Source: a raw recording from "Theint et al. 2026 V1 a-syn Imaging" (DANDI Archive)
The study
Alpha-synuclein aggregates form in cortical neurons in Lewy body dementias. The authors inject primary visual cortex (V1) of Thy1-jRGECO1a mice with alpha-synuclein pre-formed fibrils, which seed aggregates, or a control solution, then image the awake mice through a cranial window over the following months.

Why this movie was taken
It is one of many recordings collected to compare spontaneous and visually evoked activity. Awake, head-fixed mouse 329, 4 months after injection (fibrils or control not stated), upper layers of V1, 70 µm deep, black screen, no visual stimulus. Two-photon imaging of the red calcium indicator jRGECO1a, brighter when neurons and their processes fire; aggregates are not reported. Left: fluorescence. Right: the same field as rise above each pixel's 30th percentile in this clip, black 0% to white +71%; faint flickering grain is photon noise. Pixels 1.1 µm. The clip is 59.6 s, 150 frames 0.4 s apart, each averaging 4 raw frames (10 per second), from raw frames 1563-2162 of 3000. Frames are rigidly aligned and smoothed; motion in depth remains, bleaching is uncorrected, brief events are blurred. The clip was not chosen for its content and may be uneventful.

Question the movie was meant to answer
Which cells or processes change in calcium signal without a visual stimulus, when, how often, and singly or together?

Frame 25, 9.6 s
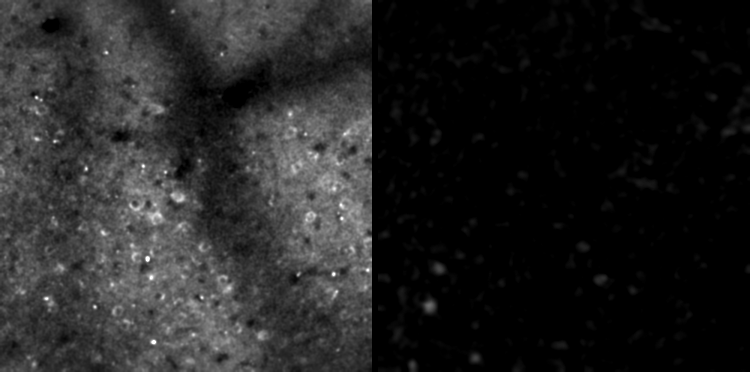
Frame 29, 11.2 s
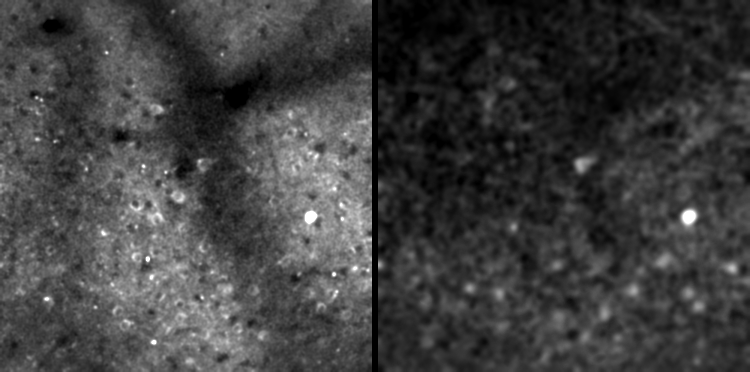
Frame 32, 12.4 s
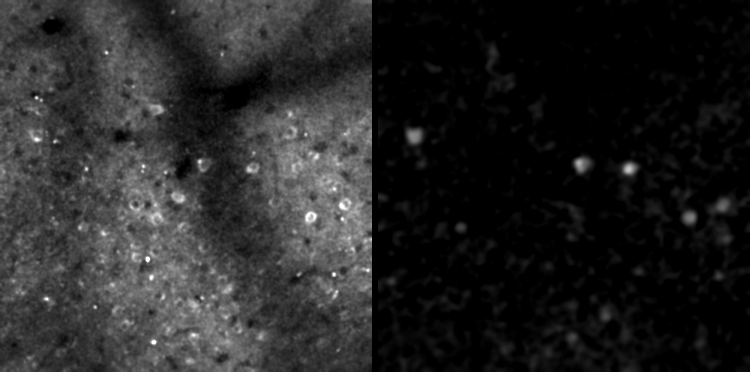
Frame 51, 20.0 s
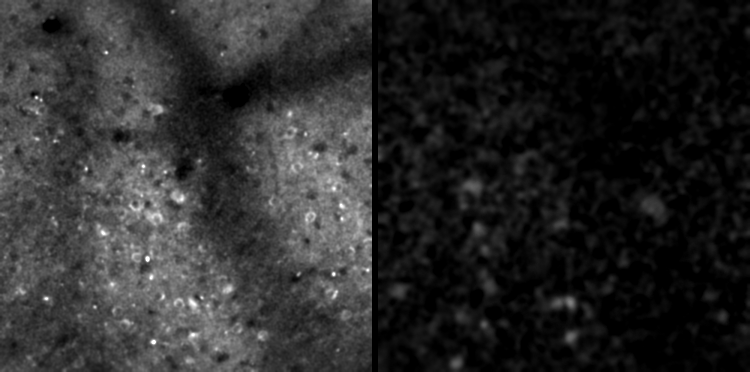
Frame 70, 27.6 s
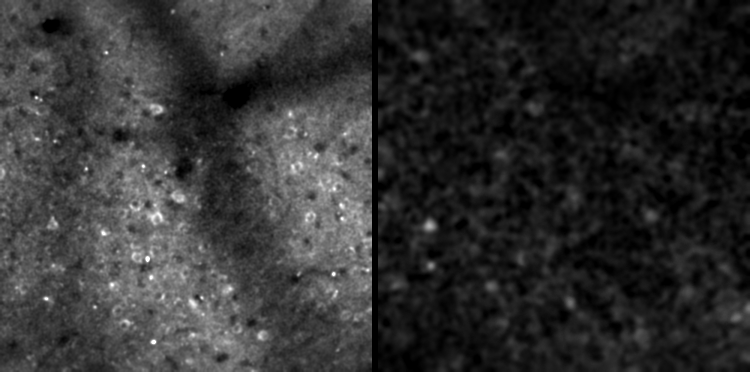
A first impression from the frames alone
Two response classes may exist: compact spots that follow neuropil, and rings that outlast it; some spots may be apical dendrites. Frames: at 11.6 and 28.8 s many compact bodies rise with the neuropil and mostly fade within a frame. At 12.4 s larger round cells stay bright although neuropil is back at baseline. Established: in layer 1/2 of Thy1 mice, apical dendrites of deeper pyramidal neurons cross the plane and can look like compact discs in section. Inference: some compact bodies could be dendrite sections, and co-active groups could be sister branches of one neuron, not ensembles of cells. This would change the cell counts and the apparent synchrony. Exceptions exist, since some compact bodies fire alone.

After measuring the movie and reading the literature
Small and large active spots, no separate behaviours
In one shallow recording, 73 of 183 active objects flashed over an area smaller than a cell body, and these may be slices of dendrites or the edges of cells; they follow the background activity slightly more and fade slightly faster than cell-sized objects, but they do not form a separate class of responses.

Evidence against comes first. The proposed classes, compact spots that follow neuropil and rings that outlast it, were not found as classes. Decay is one continuous distribution [29]. At frame 30, 7 small and 7 large objects peak; at frame 73, 5 and 8 [24]. Even the two sizes are less secure than they looked: after duplicate ROIs are removed a two-component fit still wins, but a test for a single mode is not rejected (p=0.30) [32].

What is seen is a broad range of sizes. Of 183 active objects, 73 light up over less than 7.5 px and 75 over more than 9 px [32]. The large ones show dark nuclei and sometimes dendrite stubs [14]. The small ones are not mis-measured cells: none of 120 detected artificial soma-sized events came out below 7.5 px [25].

Behaviour differs by degree. Small objects fade slightly faster (next-frame ratio 0.34 vs 0.42) [19], which equal artificial kinetics do not produce [25]. They track the neuropil slightly more steeply (1.22 vs 1.04) [32], which out-of-focus light could cause. At 12.4 s, 0 of 73 small and 5 of 75 large objects stand clear of the background (p=0.058) [32], so the reader's picture of that frame has some basis. But small objects do not fire at higher neuropil than large ones (AUC 0.49) [29], while artificial spots tied to neuropil were separated almost perfectly (AUC 0.01) [33].

Identity is untested. Dendrite sections are plausible: 40% is more than the 22% expected from random cuts through spheres [29], and faster decay is the established direction for dendrites [22]. Yet soma caps measure the same [25]. Fewer small objects appear at 200 µm in the same mouse (22 of 116) [32], but blurring this movie gives the same drop [33], so depth does not decide it. A z-stack would, and none is available.

Sister branches are not shown. None of 659 small-small pairs exceeds r=0.5 [18]; the method recovered 81% of the 42 detected artificial twins out of 63 [29], so hidden twins remain possible, especially among spots that fired once.

Averaging to 2.5 frames per second and the one-minute excerpt could hide fast differences; the right panel's smoothing explains why spots look ringless there. Superficial planes mixing dendrites and somata, and one neuron giving several ROIs, are known concerns [27, 28]. The source paper could not be opened [13]. What remains is a count from one field in one mouse of unknown injection group.

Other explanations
(1) Soma caps or partly focused cells only, about 30%: for, size overlap with injected caps; a plane grazing the top of layer 2 could hold more caps than the random-cut model; against, 40% vs 22% expected.
(2) Two response classes as proposed, about 10%: for, 0 of 73 vs 5 of 75 at frame 32, small ROIs less often active in quiet frames (0.83% vs 1.51% of ROI-frames), slightly steeper neuropil slope, slightly faster decay [32, 19]; against, one-component decay, equal event rank, mixed membership at both named frames. The test can see it: injected spots tied to neuropil peaks gave rank AUC 0.01 and injected faster decay gave AUC 0.89 [33]; real values 0.49 and 0.66 [29]. The steeper slope is also what more out-of-focus neuropil in a small ROI would give.
(3) Sister branches drive co-activity, about 10%: 0 of 659 small-small pairs among 37 ROIs with two or more events exceed r=0.5 [18]. Of 63 injected twins, both members were detected in 42; 81% of those exceeded 0.5, so overall recovery is near half [29]. About half of small ROIs fired once [29] and are untested.
(4) Drift, depth motion or noise: largest shift 1 raw px (record), 3% brightness loss, 0 negative vs 882 positive excursions at z>6 [8]. Unlikely as the general cause.

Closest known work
Nearest: PMC8211867 (opened in passages [28]), superficial two-photon imaging in macaque motor cortex. It takes elongated ROIs as dendrites or axons and flags pairs at r>=0.6-0.8 as probable duplicates of one neuron (187 and 828 of 4365 ROIs). Same concern and same pair test; differs in species, indicator and ROI shape. Left as new: only the count in this one field.
PMC10860604 (opened in passages [27]): mouse V1, layer 2/3 dendrites at 50-75 µm, somata at 175 µm; discontinuous ROIs avoid splitting a dendrite. Does not separate the two within one plane in the passages read.
PMC6974354 (opened in passages [22]): sister tuft branches correlate at r=0.92; dendritic events rise and decay faster than somatic ones.
PMC6181368 (opened in passages [21]): Thy1-jRGECO1a lines; layer 5 typically above layer 2/3, half-decay 110-180 ms, lysosomal accumulation.
PMC8643497 (opened in passages [30]): fibril-seeded mice, layer 2/3 at 200-300 µm, manual ROIs.

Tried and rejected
Depth as a control: weakened, because a 1.4 px blur of this movie mimics the 200 µm share (16%; 0.7 px gives 32%, 1.0 px 28%) [33]. Bimodality: fails Silverman after removing duplicates (p=0.30) and in each half of the clip [32]. Two-class neuropil rank: BIC favours two (-28.9 vs -18.4), but size does not predict rank [29]. Residual correlation with neuropil: 0.109 vs 0.069, p=0.09 [24]. Pair search: 8 pairs above r=0.5 (null 1.2), none small-small, 3 small-large, 2 large-large, the rest with a 7.5-9 px ROI; top 0.66 against a null 95% maximum of 0.63; duplicate ROIs inflate these counts [18]. The r=1.0 pair in 342 at 87 µm is 18 px apart with 15 px footprints and is probably one object counted twice [18]. Size excess over 200 µm persists at SNR >7 and >9 (34% and 27% vs 12% and 10%) [29], but blur is not excluded. Rectangular processing: rigid alignment, 75% resizing, 1 px smoothing and 0.4 s averaging limit size and decay; they act equally on all ROIs and could merge fine kinetic classes or hide thin dendrites. The 59.6 s excerpt leaves about half of ROIs with one event.

